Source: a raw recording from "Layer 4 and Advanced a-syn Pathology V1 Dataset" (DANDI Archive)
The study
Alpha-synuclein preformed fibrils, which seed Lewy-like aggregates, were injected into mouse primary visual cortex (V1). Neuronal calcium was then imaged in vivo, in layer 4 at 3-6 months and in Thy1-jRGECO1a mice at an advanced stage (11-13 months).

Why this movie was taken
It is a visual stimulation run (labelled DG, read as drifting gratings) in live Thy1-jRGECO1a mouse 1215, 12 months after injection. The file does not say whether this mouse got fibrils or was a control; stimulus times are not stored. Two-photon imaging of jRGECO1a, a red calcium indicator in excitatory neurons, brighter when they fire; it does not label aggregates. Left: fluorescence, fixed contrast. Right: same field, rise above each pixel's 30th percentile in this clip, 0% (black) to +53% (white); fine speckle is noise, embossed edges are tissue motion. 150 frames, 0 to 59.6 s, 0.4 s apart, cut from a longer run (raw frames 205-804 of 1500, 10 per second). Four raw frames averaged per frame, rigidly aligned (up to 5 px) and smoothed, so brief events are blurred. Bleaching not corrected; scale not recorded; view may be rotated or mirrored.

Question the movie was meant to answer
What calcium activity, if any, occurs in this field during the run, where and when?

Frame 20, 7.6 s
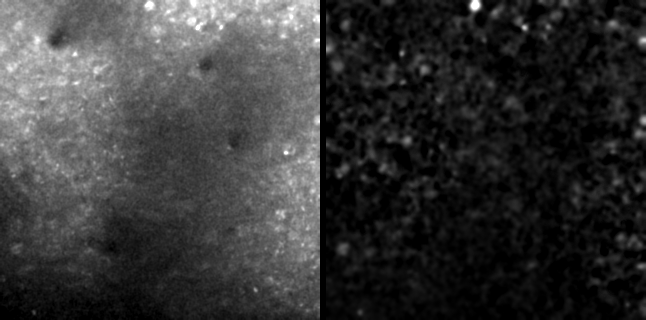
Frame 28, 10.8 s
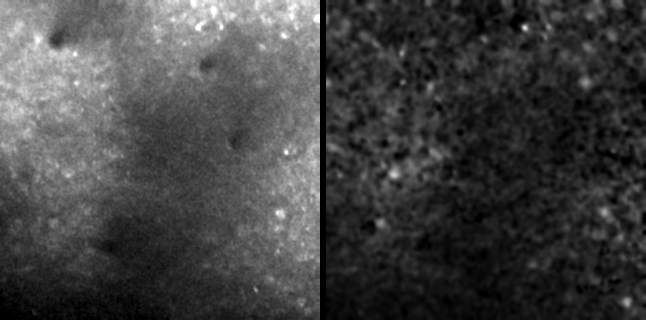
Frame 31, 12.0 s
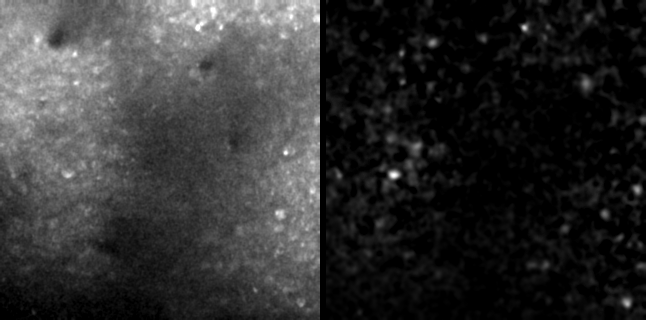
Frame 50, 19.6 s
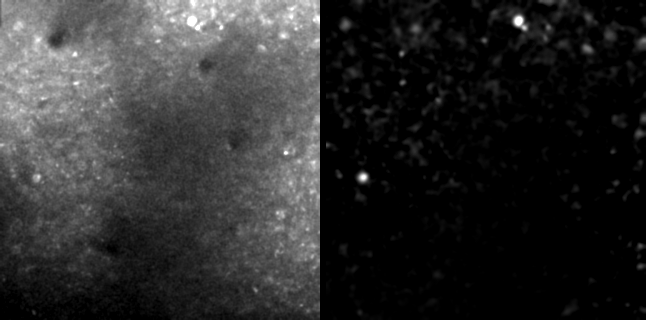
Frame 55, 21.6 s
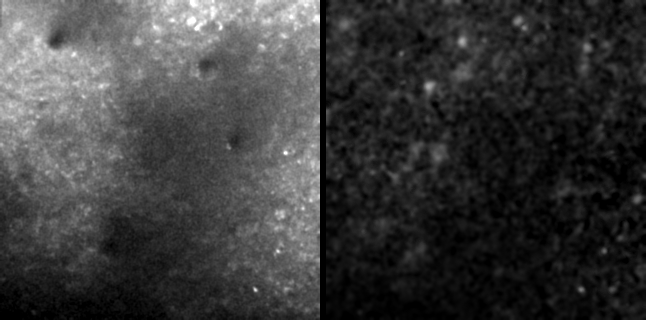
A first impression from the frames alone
Distant neurons repeatedly become active in the same cycle, suggesting a distributed ensemble. Seen: the dim-zone soma is raised in one fixed place at 35.6, 47.6 and 59.2-59.6 s, each time with the right-edge neuron (about 35.4, 47.4 and 59.6 s). A weaker patch lies in the same place at 3.2 and 15.2 s, again close to right-edge activity. One upper-border soma joins the right-edge neuron near 3.6, 7.4 and 59.4 s. Known: V1 neurons with similar tuning can respond together without being neighbours. Inference: these cells may share orientation preference or a common input and skip the same non-preferred stimuli. The notes treat the events mostly one by one. The early dim-zone patches are close to noise and the shared haze could add to them.

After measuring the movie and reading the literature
Two distant cells brighten in the same stimulus cycles
In one minute of a visual stimulation run in mouse visual cortex, two neurons far apart brighten in a shared 4-second rhythm and tend to be strong in the same cycles, which fits ordinary responses to shared stimuli, although the stimulus times are missing and such a pair could also arise by chance.

Two things first. The decisive test, comparing each cell's tuning with the grating log, cannot be run because the log is missing. And a test that could be run, correction for the many pairs a reader might have picked, came out against this pair being exceptional (p 0.45-0.95).

The dim-zone cell is real. A soma-sized spot brightens in one fixed place and survives neuropil subtraction. It has seven clear peaks, near 3.6, 15.6, 31.2, 35.4, 43.2, 47.6 and 59.6 s, and the cell cut by the right border brightens at all seven. Haze, motion, focus and border fill do not account for this.

All three named cells follow a 4.0 s rhythm. So do 26 of 231 spots here and some in 3 of 3 other grating runs, weakly in one (6 of 113), but none in 2 spontaneous runs. The same processing was used for all, so averaging four frames or cutting a 60 s excerpt did not create the rhythm. Smoothing does widen events and hides order within a second, and display clipping flattens the largest edge and upper-cell peaks. The excerpt leaves only 15 cycles.

A common rhythm makes any cells look co-active, so I tested agreement of strength from cycle to cycle. One of three pairs passes: dim-edge, r 0.65-0.71, falling to 0.34 (p 0.009) when the mean waveform is removed. Dim-top fails. Edge-top is undecided: it beats all whole-cycle shifts at frame level, but its cycle amplitudes do not agree significantly. A three-cell ensemble is not supported.

The same field was imaged without stimulation. The 4 s rhythm is gone. Small correlations remain: dim-edge 0.17-0.22, above most circular shifts, and edge-top 0.24 (p 0.014), yet dim-edge shows nothing in 4 s bins. One minute cannot settle whether the cells are linked at rest.

The best account is that two distant neurons answer overlapping stimuli; chance agreement and shared arousal remain. This is expected: orientation preferences in mouse V1 are intermixed, and response similarity does not depend on distance, as in the 1653 pairs here (rho 0.05). The cause is inferred, not shown. Nothing bears on alpha-synuclein, since the injection group is unknown. The record names no paper and none was found.

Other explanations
Probabilities below share the remaining 35%, as the main reason for dim-edge agreement within the stimulus rhythm.
1) Chance agreement of two stimulus-locked cells, about 15%. For: corrected p 0.45-0.95; 10 pairs against 3.2 by chance. Against: both halves of the movie agree (0.68, 0.82), uncorrected p 0.006-0.009.
2) Shared arousal gain or noise correlation, about 12%. For: 15 unlabelled cycles cannot exclude it; edge correlates 0.71 with the population mean. Against: dim-edge r is 0.65 after that mean is removed.
3) Intrinsic ensemble that fires without stimulation, about 5%. For: in the spontaneous run dim-edge frame r 0.17-0.22 exceeds most circular shifts (p 0.007-0.035), and edge-top waveform-removed r is 0.24 (p 0.014). Against: dim-edge in 4 s bins -0.13 to 0.10; block-shuffled p 0.14; dim-top 0.01-0.02; r 0.17 lies within the top 10% of random spots against one cell but not the other. The three-cell version is not supported.
4) Haze, motion, focus or border fill, about 3%. Against: r insensitive to neuropil coefficient; of 113 control spots in the dim zone the median r with the edge cell is -0.02; regressing out motion and focus leaves frame r 0.63. For: one control spot reaches r 0.59, and one a 4 s share of 0.21.

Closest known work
Nearest: PMC4040453 (opened, passages): two-photon imaging of mouse V1 with gratings; signal correlation and preferred-direction difference do not depend on distance between somata, while noise correlation does. Same: distant cells can share responses. Here 1653 responsive pairs show almost no dependence on distance (rho 0.05). Differs: known stimuli and repeats; no fibrils.
PMC5078743 (opened, passages): orientation preferences mixed salt-and-pepper in mouse V1. Differs: mapped tuning.
PMC11015011 (opened, passages): ensembles of co-active V1 neurons under gratings. Differs: ensembles tested statistically.
PMC6181368 (opened, passages): drifting-grating responses in Thy1-jRGECO1a V1. Differs: younger, anaesthetised, no fibrils.
PMC8643497 (opened, passages): pairwise correlations in S1 rise during whisking after striatal fibrils. Differs: area, condition, controls.
Left as new: nothing general; only that this one pair does it in this mouse.

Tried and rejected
Neuropil haze (coefficients 0-1.2, 113 control spots); motion and focus; border fill (edge brightening rises smoothly over the last columns); a single population gain; a three-cell group. A repeating stimulus order was sought in 4 grating runs and not found (p 0.13-0.54). Distance dependence was sought and not found in 4 grating runs (rho -0.07 to 0.05; p 0.03 in this movie, tiny and of opposite sign to local clustering).

